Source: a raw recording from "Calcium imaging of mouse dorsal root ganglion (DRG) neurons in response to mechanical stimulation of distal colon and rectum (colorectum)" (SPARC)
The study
The authors image mouse dorsal root ganglia (DRG) ex vivo, still connected to the distal colon and rectum, to characterise how colorectal sensory neurons respond to mechanical and chemical stimuli and where they lie in the ganglia.

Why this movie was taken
It is one of many recordings across ganglia, mice and stimuli, not chosen for its content, so it may be uneventful. It shows the T13 DRG of mouse 20200101 (male, 13.5 weeks, saline group). The stimulus, read from the file name, is mucosal shear (fluid flow along the colorectal lining); onset times are not recorded. VGLUT2 sensory neurons express GCaMP6f (brighter when calcium rises); widefield. Only a small share of a ganglion's neurons serve the colon. Top: fluorescence as deposited, reduced in size. Bottom: same field, aligned, each spot's rise over its baseline relative to its surroundings (black none, white 4%), lightly smoothed in space and time. It hides field-wide changes; focus shifts, movement or drifting debris can light it up, and rings or crescents during tissue shifts are probably dust. 180 frames, one in 10 of 1800, so brief events can be missed. No time stamps (complete recordings in this series last about 30 to 35 s); scale unknown.

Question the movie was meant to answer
Do any neurons in this ganglion change their calcium signal during mucosal shear, and if so which, where and when?

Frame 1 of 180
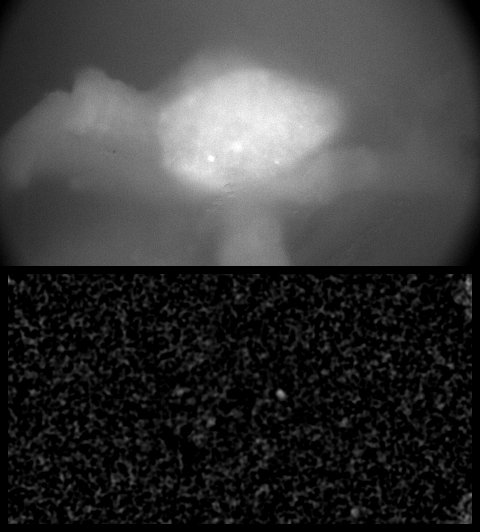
The T13 ganglion houses the cell bodies of sensory neurons whose peripheral axons reach body wall and viscera and whose central axons enter the spinal cord. It is the bright, lens-shaped mass, packed with VGLUT2 neurons expressing GCaMP6f; the dimmer tissue on either side and the stalk below are probably roots and nerve branches, where axons hold less indicator.

Only a few of these neurons should innervate the colon. In other work, flow along the mucosa deforms afferent endings, opens mechanosensitive channels and triggers spikes that travel to the ganglion and invade the soma, where voltage-gated channels admit calcium. A responding neuron should therefore brighten alone, quickly, then fade over about a second as calcium is cleared.

Most of the ganglion looks quiet now. Two or three somata near its lower margin are already bright in raw fluorescence but show little rise, which fits high indicator content, high resting calcium or poor cell health better than firing. One compact, soma-sized spot right of the ganglion's centre, away from those cells, stands above its baseline. It may be a neuron with raised calcium, perhaps spontaneously active, but one frame cannot show its time course, and stimulus onset is unknown, so it cannot yet be tied to shear.

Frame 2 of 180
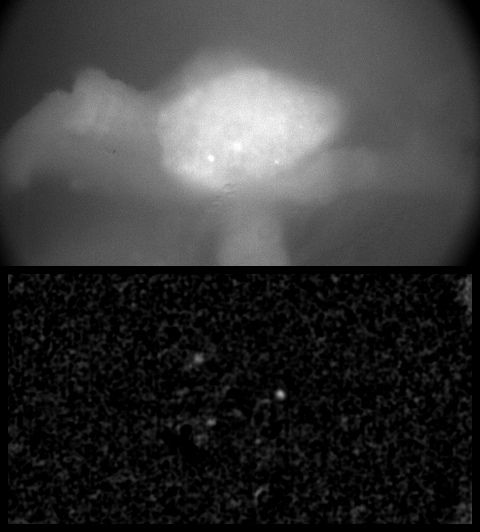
The neuron just right of the ganglion's centre keeps its calcium raised: the same compact spot stays above baseline, now clearer against a quieter background. Persistence in one place makes a real soma more likely than noise. Frames are probably about 0.2 s apart, and GCaMP6f decays over a few hundred milliseconds, so one burst of spikes just before recording or continued firing would both fit.

A second candidate appears in the upper left of the ganglion, where a soft, soma-sized spot rises from a level indistinguishable from noise. A neuron there may have begun to fire, though the rise is small and needs to last. The brightest soma near the lower margin also shows a faint rise, but with dark patches beside it, a slight tissue shift could explain this as well as calcium entry.

The rest of the ganglion stays quiet, so any activity is confined to a few scattered cells. Without the onset time, it could be spontaneous or shear-evoked.

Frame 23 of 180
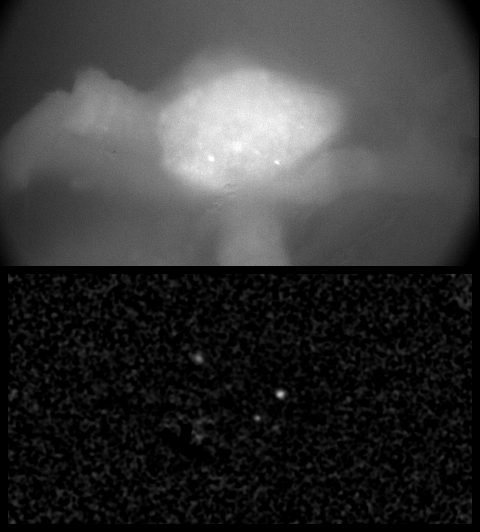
Two neurons cycle their calcium independently. The upper-left cell, only a tentative candidate before, climbs to a peak near frames 10 to 11 and then declines, still raised at nearly half its peak. The cell right of centre does nearly the opposite: its calcium falls until about frame 9, recovers by frame 13, stays high through frame 19 and is easing again. A tissue or focus shift would be unlikely to move two fixed, compact spots in opposite directions, so these are probably real somatic transients. Each lasts one to a few seconds, longer than GCaMP6f needs to report and clear one spike, so trains of spikes are likely.

The largest change in raw fluorescence belongs to the small bright body at the lower-right margin. It dims until about frame 9, then steps from about 8% to 20% above its surroundings by frame 15 and stays there. The brightest soma near it holds steady, so general refocusing is unlikely; a burst followed by sustained calcium would fit, or one small body coming into focus. The rise map barely shows it, probably because its baseline comes from the bright period.

A third small spot, below and left of the right-of-centre cell, emerges from about frame 13 and strengthens to frame 23. The staggered timing suggests each cell follows its own ending or excitability; shear or spontaneous firing could drive this.

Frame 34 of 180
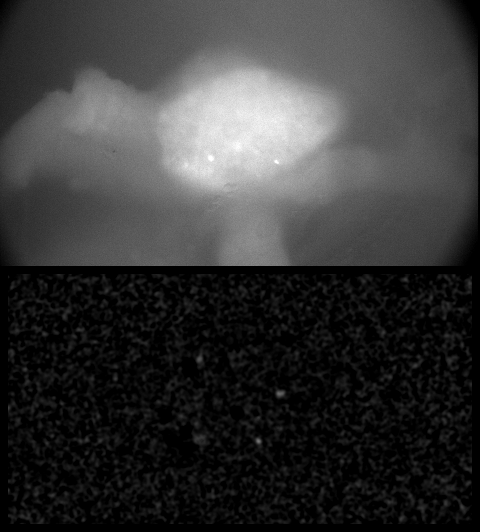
The two main neurons hold their calcium up for most of this interval, then lose it together. The upper-left cell rises again slightly by about frame 25, and the right-of-centre cell stays high through frame 30, so the decline I described in both at frame 23 was not the end of their activity. Both then drop sharply by frame 34, in under a second. That speed fits calcium clearance and GCaMP6f decay after firing stops.

Their shared timing, unlike the earlier opposite changes, could mean that a common drive ended. However, the larger, softer bright cells also dim slowly over the interval, so a slight focus drift may contribute.

The third spot, below the right-of-centre cell, stays raised through about frame 29 and falls by frame 32. Since it emerged before frame 23 in the same place, it has been up for roughly three seconds, which makes a small, firing neuron more likely than noise. Another small spot appears nearer the ganglion's lower margin from about frame 31 and strengthens by frame 34. It could be a newly active neuron, but movement or debris is not excluded. Nothing here identifies shear onset or offset.

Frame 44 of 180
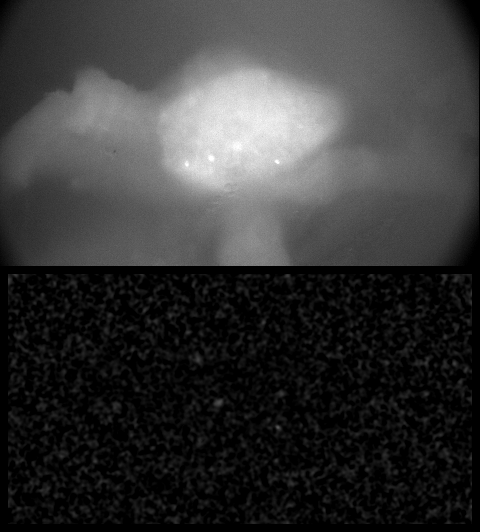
The small bright body at the lower left brightens strongly and stays bright, the largest change in this interval. It stands about 6% above its surroundings at frame 32, begins to climb at 34 and reaches about 20% by frames 42 to 44, in one fixed place. Its bright neighbour and the lower-right body keep their brightness and sharpness, which argues against general refocusing. A cell loading calcium for more than a second would fit; a single small body entering focus is not excluded. The rise map hides the step, probably because its baseline is drawn from the bright period.

Elsewhere, activity passes between neurons. The right-of-centre cell keeps its calcium moderately raised until about frame 39, then falls near background by frame 41, while the upper-left cell stays faintly raised and weakens only near the end. Their separate declines weaken my suggestion at frame 34 that a common drive had ended.

A new candidate, left of the ganglion's centre, appears at about frame 36 and remains weakly raised through frame 44, perhaps a neuron firing slowly or repeatedly. The lower-margin spot fades by frame 39, returns at frame 41 and is lost again. Unsynchronised activity fits spontaneous firing, but shear responses remain possible.

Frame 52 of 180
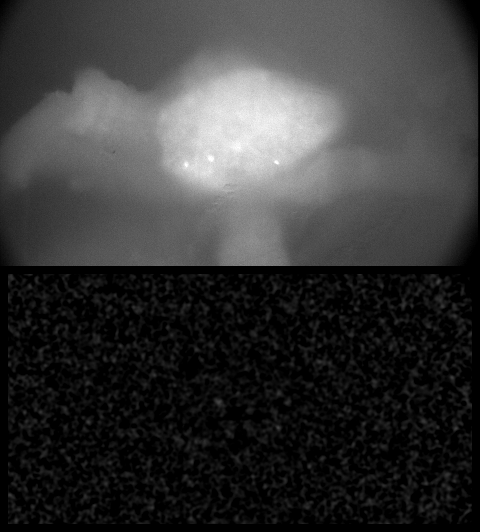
Activity stays low and steady, with no new neuron recruited. The neuron left of the ganglion's centre, tentative at frame 44, holds the small rise it already had, is strongest around frames 47 to 48 and eases slightly by frame 52. Having stayed raised in one fixed place for nearly three seconds, it behaves like a real soma that fires slowly or repeatedly rather than one that fired a single short burst.

The other cells do not follow it. The upper-left neuron sinks into the background, probably because its firing stopped. The right-of-centre neuron is weak, brightens briefly around frames 49 to 51 and fades again, a change barely above noise. The lower-left bright body keeps the high level it reached by frame 44, about 20% above its surroundings, so its brightening was not a flicker. The lower-right body is equally steady, with a small rise throughout.

By frame 52 few cells show a rise. Separate time courses fit spontaneous firing better than a shared shear response, though a single shear-sensitive afferent remains possible.

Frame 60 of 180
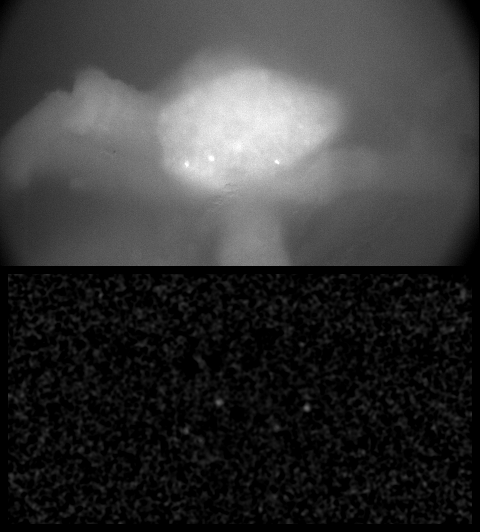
A neuron nearer the ganglion's right margin, not picked out before, begins to load calcium. Its soma is barely distinguishable from background through frame 53, shows a faint rise at frame 55 and strengthens steadily to frame 60. A climb lasting about a second is slower than GCaMP6f's response to one spike, so repeated firing, each spike adding calcium faster than it is cleared, is the likelier cause.

The left-of-centre neuron keeps and slightly increases its small rise over the same interval. Two cells now rise together, which weakens the argument for spontaneous firing from separate time courses. A common input such as shear is possible, but two cells could overlap by chance.

The bright lower-left body creeps up a little further, from about 20% to 22% above its surroundings, which is why it now also shows in the rise map from about frame 55. It does not shift measurably, so this is more likely the tail of its earlier lasting brightening than movement. The lower-right body keeps its small, steady rise. Most of the ganglion remains quiet.

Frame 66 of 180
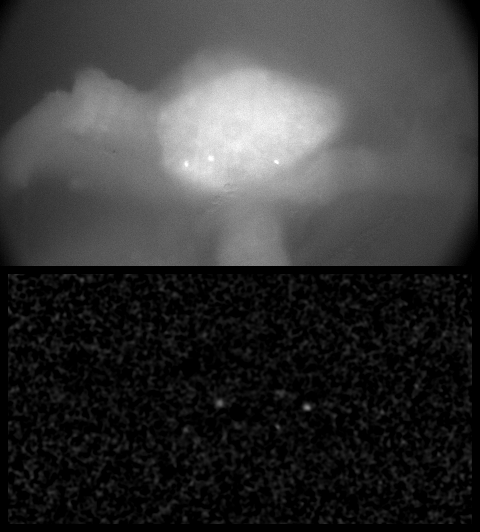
The neuron near the ganglion's right margin is holding its calcium up and adding a little more: its spot is steady through about frame 63, then slightly stronger through frame 66. It has now been raised for roughly two seconds since frame 55 without a decline. GCaMP6f would have largely decayed after one brief burst, so continued firing, with calcium entry matching or slightly exceeding clearance, is the likelier cause. The left-of-centre neuron also stays raised, with small fluctuations but no clear rise or fall.

Two separate cells sustaining calcium together makes a shared, lasting drive such as shear flow somewhat more plausible, but their unequal time courses and the unknown stimulus onset leave spontaneous firing open.

The lower-left and lower-right bright bodies stay bright without change. A faint patch right of the ganglion's centre at the end may be the earlier neuron resuming, but it is barely above noise.

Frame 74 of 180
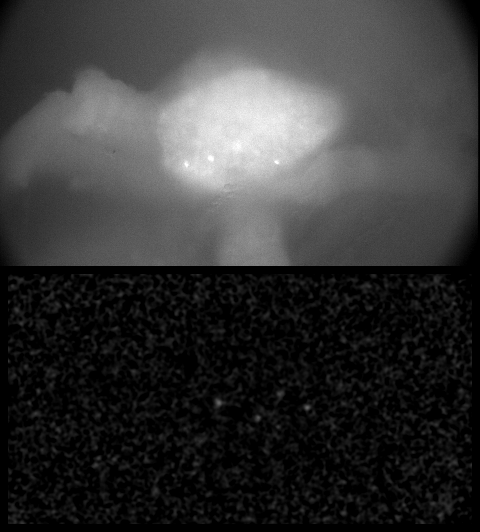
The neuron near the ganglion's right margin begins to clear part of its calcium. It peaks around frames 69 to 71, then falls to little more than half that rise by frame 74. Slower firing would explain this, since GCaMP6f decay then exposes calcium removal. The left-of-centre neuron follows a different course: it dips slightly around frames 69 to 71 and recovers by frame 74. These separate courses weaken the idea of one shared, lasting drive, although afferents can adapt to shear at different rates.

The small cell below and left of right-of-centre, last active at frames 13 to 31, returns at about frame 71 in the same place. A second episode at a fixed position favours a real, repeatedly firing neuron over a drifting particle. The earlier right-of-centre neuron also rises weakly at frames 73 to 74. However, the large low-centre soma and a soft cell at the upper left are dimmest near frame 70, and the low-centre soma then sharpens, so a slight focus change probably accompanies these returns and may exaggerate them. The lower-right bright body loses most of its small rise in the map but stays bright in raw fluorescence.

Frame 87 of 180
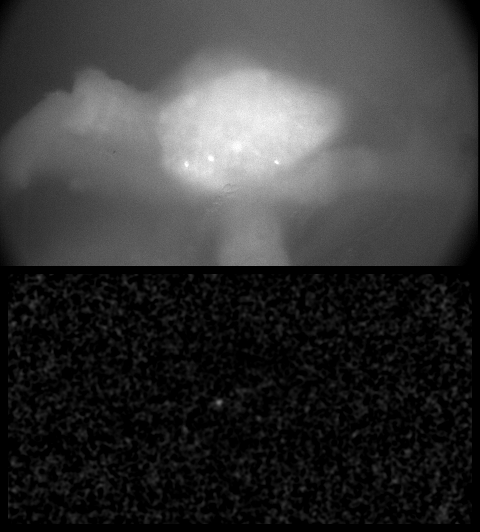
Three neurons in the ganglion's right half lose their calcium rise nearly together, while the left-of-centre neuron keeps its own. The right-margin neuron holds its reduced rise, with a small recovery near frame 78, until about frame 83. The small cell below and left of right-of-centre strengthens at frames 75 to 81 and holds for over a second, in the same place as its episode around frame 23, so a real soma that fires repeatedly is likely. The right-of-centre neuron is only weakly raised. All three then fade between frames 83 and 87: the right-of-centre cell reaches background, the other two keep roughly half. That is fast enough for GCaMP6f decay after firing slows.

A shared drive ending, such as shear, could explain this, but the left-of-centre neuron, at its strongest near frame 79, dims only slightly and remains clear at frame 87. The low-centre soma's raw brightness is still recovering, so a focus change could contribute to the joint fade.

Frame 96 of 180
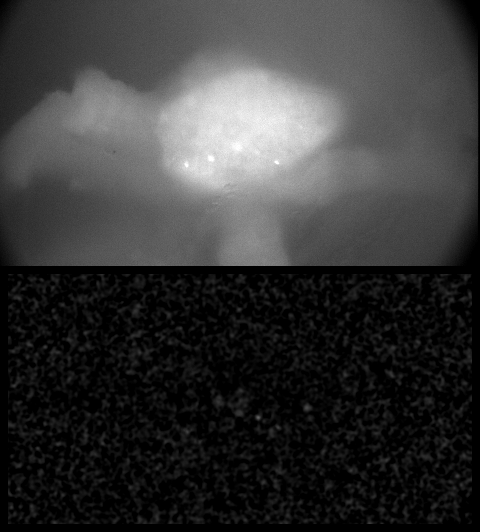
The left-of-centre neuron lets its calcium fall part of the way after staying raised, with dips, since about frame 36. Its compact spot is clear through frame 91, weakens by frame 93 and is faint by frame 96. Sustained firing that then slowed would explain this, with clearance and GCaMP6f decay setting the fall.

The right-margin neuron does the reverse: low at frame 87, it shows a small rise again by frame 91 and keeps it to frame 96. It probably resumed faster firing, which weakens the idea from frame 87 that a shared drive such as shear had ended.

The pinpoint spot between these two cells is the same small cell that was active around frames 23 and 71 to 83. It never faded fully and strengthens again over frames 91 to 96, so its activity waxes and wanes like that of a repeatedly firing neuron. A diffuse patch nearby borders the bright low-centre soma, which has been regaining brightness since about frame 75; a focus change is likelier than calcium entry there.

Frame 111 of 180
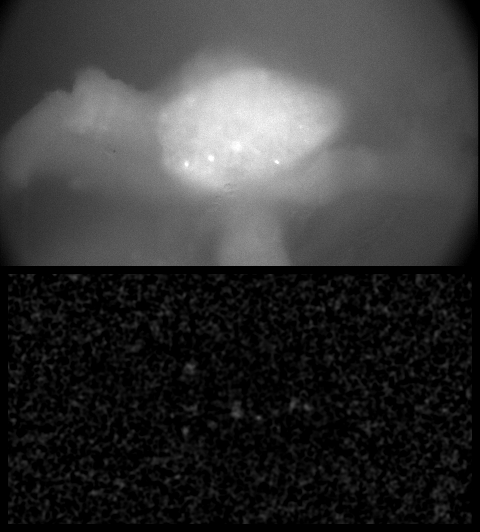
Several neurons now carry small calcium rises, but focus probably contributes to some of them. The right-margin neuron stays raised through about frame 106, then weakens slightly, consistent with a train of spikes slowing. The left-of-centre neuron keeps a small, compact rise until about frame 107 and then fades. The small cell between the low-centre and lower-right bright somata stays raised, strongest at about frames 101 to 105, so it is no longer doubtful that something at that fixed position keeps brightening.

A larger, softer soma just below and left of the early upper-left neuron emerges by frame 109 and persists at 111. It is a different cell, more than a soma's width away, and its brightness rises together with the large low-centre soma, which peaks near frame 109. Two separate, soft cells changing in step are better explained by refocusing than by calcium entry. A faint rise from about frame 105, clearest at 111, comes from another new position, between the right-of-centre and right-margin neurons. The lower-left bright body stays bright. This clustering is therefore weak evidence for a shear response.

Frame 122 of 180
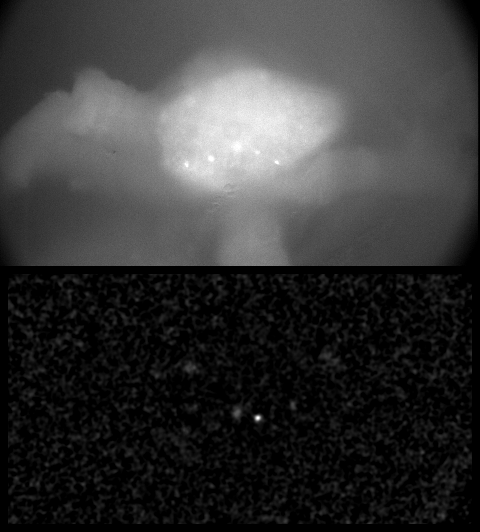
The small cell between the low-centre soma and the lower-right bright soma now takes on its strongest calcium load so far, the strongest rise since the upper-left and right-of-centre transients of the first few seconds. It brightens steeply from frame 111 to about 115, is near its maximum by 118 and holds there through 122. Its body stands about 12% above its surroundings in raw fluorescence, against 5% before the rise. A climb of about a second followed by a plateau without decay fits a sustained train of spikes, with calcium entry balancing clearance.

The same position was active around frames 23, 71 to 83 and 95 to 107, so this is the latest of several episodes in one fixed body, and a particle drifting through is unlikely. Refocusing alone is also a weak explanation, because the neighbouring bright somata do not gain similarly. Calcium overload in a damaged cell would also give a plateau, so the decay will be informative.

The low-centre soma and the larger, softer upper-left cell keep small, steady rises that may reflect focus. The faint cell between right-of-centre and right-margin weakens by frame 113 and returns by about 119, while the right-margin cell fades. A shear-driven afferent is plausible, but spontaneous firing remains possible without the onset time.

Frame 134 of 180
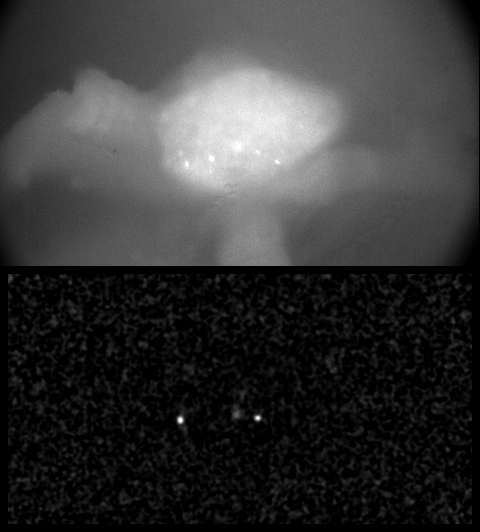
A second small, bright source, just above the lower-left bright soma, rapidly takes on a strong signal. It is near background through about frame 130, appears at frames 131 to 132 and is intense by 134, when a new point also stands out in raw fluorescence. A rise within well under a second fits a high-frequency burst flooding a soma with calcium. The two brighter bodies beside it do not change, which argues against general refocusing.

The small cell beside the low-centre soma stays raised throughout, apart from a brief dip near frame 125, and is only slightly weaker at the end. More than three seconds near plateau fits continued firing, but also calcium overload or a bright body held in focus. Both sources look tighter than the soft, soma-sized spots seen earlier, so small superficial cells are likely, and fixed bright particles are not excluded.

Softer, weaker rises appear around frames 123 to 131 in the larger upper-left cell, a cell at the upper right of the ganglion, the faint cell between right-of-centre and right-margin, and one beside the low-centre soma. All ease by about frame 134, so a focus change may shape them. Successive onsets several seconds apart do not require shared shear drive.

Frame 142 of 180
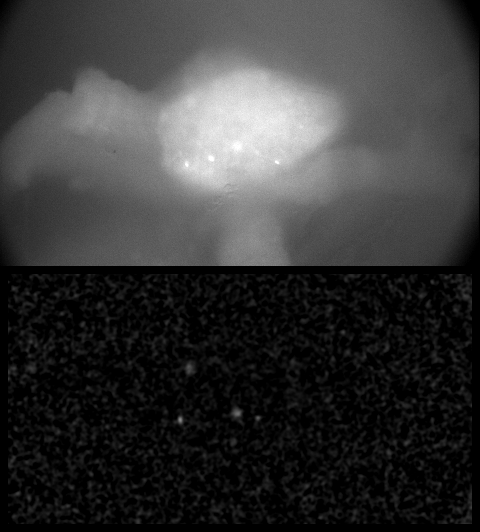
The two small, bright sources now lose their signal, as neurons would when firing slows or stops and pumps and mitochondria clear calcium. The cell beside the low-centre soma falls first and smoothly, fastest up to about frame 137, then with a slower tail to a faint rise at 142. The source above the lower-left bright soma holds strong through about frame 137 and then fades, and both points nearly vanish from the raw fluorescence. A staggered decay lasting about a second or more fits GCaMP6f reporting two separate spike trains, and makes lasting calcium overload in damaged cells unlikely.

The larger, softer upper-left cell regains a soft rise from about frame 137, and the low-centre soma strengthens slightly. Because these two have changed in step since about frame 75, refocusing probably contributes, and it could dim the second source. It explains the first cell less well, since that brightened alongside them earlier. Separate onsets and declines still do not identify shear.

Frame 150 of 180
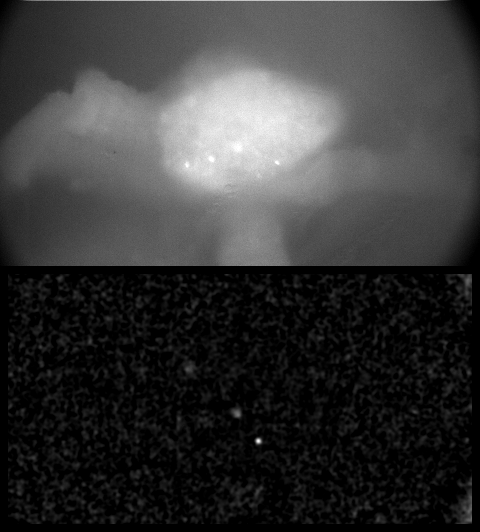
A third small cell, near the ganglion's lower margin and directly below the one beside the low-centre soma, now loads calcium strongly. It occupies the same place as the faint, intermittent lower-margin spot of frames 31 to 44, so it was probably weakly active then. It is barely detectable at frame 143, clear by 145, changes little to 147, then climbs to an intense signal at 149 to 150, when a point also emerges there in raw fluorescence. This stepped rise over about a second fits an initial burst followed by faster firing.

The cell above it finishes fading as this one begins. Both positions stay fixed, with no signal travelling between them, so one drifting particle is unlikely. The source above the lower-left bright soma also fades close to background by about frame 149, while the low-centre soma and the softer upper-left cell keep their small rises.

The tissue shifts slightly at about frames 144 to 145, just as this cell begins to rise, so a tiny bright body coming into focus remains possible, although the other bright bodies do not gain. Compact sources activating in turn look more like independent firing than a synchronous shear response, although afferents with different thresholds could be recruited successively.

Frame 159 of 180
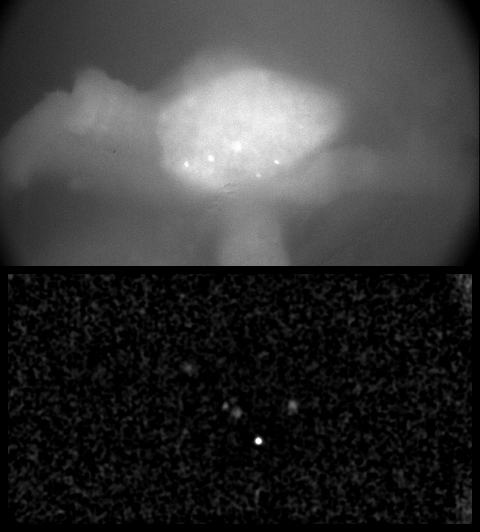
The small neuron near the ganglion's lower margin keeps accumulating calcium. Its clipped rise looks like a plateau from about frame 155, but in raw fluorescence the soma climbs steadily, from about 8% above its surroundings at frame 150 to about 16% at 159. A climb lasting more than a second and a half fits continued spiking in which entry exceeds clearance. The other bright somata do not gain with it, which argues against general refocusing, though one small bright body sharpening is still possible while the tissue sits slightly shifted.

A larger, softer soma in the right half, lying between the right-of-centre and right-margin neurons, begins to rise at about frame 153 and is clearest at 159. It is the cell that rose faintly around frames 105 to 129, not either of those neighbours. This gradual climb fits slow, repeated firing. The softer upper-left cell and the low-centre soma keep small rises, while a small spot beside the low-centre soma emerges by frame 159 and is unconfirmed. Overlapping but differently paced activity leaves both shear and spontaneous firing open.

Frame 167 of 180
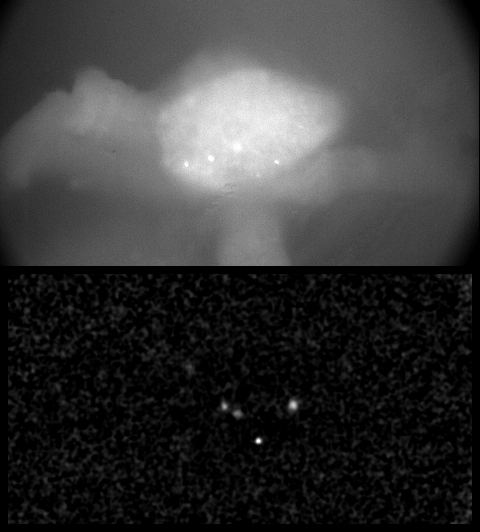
The neuron in the ganglion's right half, between the right-of-centre and right-margin cells, keeps loading calcium. Its soft spot strengthens clearly to about frame 163 and climbs a little further by 167. More than two seconds of rise since frame 153 fits repeated spiking in which entry outpaces clearance.

The spot beside the low-centre soma, unconfirmed at frame 159, strengthens by about frame 162 and then holds for roughly a second, so a second active neuron is likely. It lies about one soma's width from the earlier left-of-centre cell, so it is probably a neighbour. The low-centre soma next to it hardly gains, which argues against simple refocusing there.

The small lower-margin cell goes the other way. In raw fluorescence it falls from about 16% above its surroundings to about 10% by frame 167, while its clipped rise shrinks only a little. Slower firing and calcium clearance would explain this, but the fall follows the tissue's return to its earlier position near frame 160, so focus may contribute. Two cells rising as another falls does not rule out shear, but shows no common onset.

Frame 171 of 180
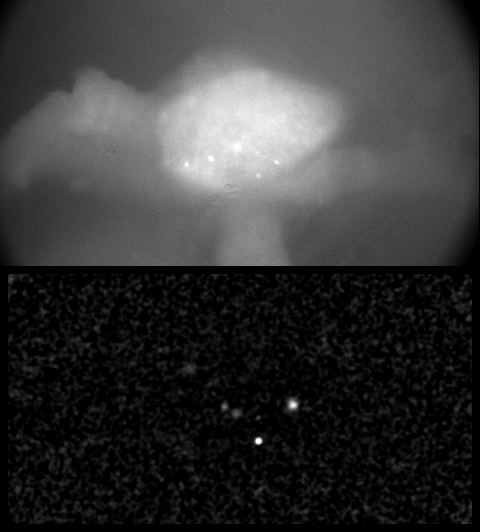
The small lower-margin neuron regains calcium signal rather than continuing to clear it. Its clipped spot broadens from frame 168, and its soma stands out again in raw fluorescence by 171. Another volley of spikes over well under a second would do this, so the slowing I inferred at frame 167 was at most a brief pause. The small cell directly above it, active around frames 115 to 134, also returns faintly from frame 168, peaks near 169 to 170 and weakens slightly. Because both small points re-emerge together in raw fluorescence, a slight focus shift may explain the dip and recovery as well as renewed firing would.

The neuron in the ganglion's right half keeps gaining calcium, slowly and steadily, which supports continued repetitive firing. The cell beside the low-centre soma goes the other way: it holds through frame 169 and then weakens, as if its firing had slowed. These differing courses still show no shared shear onset.

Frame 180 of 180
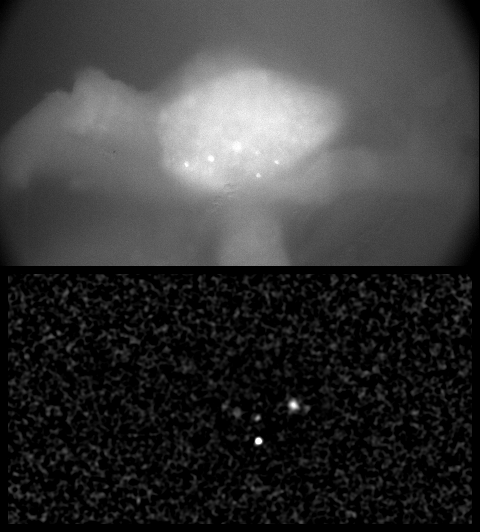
The ganglion ends with two neurons still holding high calcium and no sign of a coordinated switch-off. The small lower-margin neuron looks constant in the clipped rise map, but in raw fluorescence it keeps climbing to about 22% above its surroundings, its highest level yet. The right-half neuron slows its climb after about frame 173 and holds steady. Rises and plateaus well beyond GCaMP6f decay fit sustained firing, with calcium entry matching or exceeding clearance.

The faint spot beside the right-half neuron, from about frame 169, sits exactly where the right-margin neuron was active earlier and strengthens to frame 180, so that cell has probably resumed firing. The cell beside the low-centre soma weakens to about half its earlier rise. The small cell above the lower-margin neuron remains faint and looks stronger only at 180, where the background is noisier. The softer upper-left cell changes little.

Overall, a few scattered neurons probably do change their calcium, several repeatedly, but at staggered times. That favours independent, perhaps spontaneous firing. Shear-sensitive afferents may be among them, but without the onset time none can be identified.

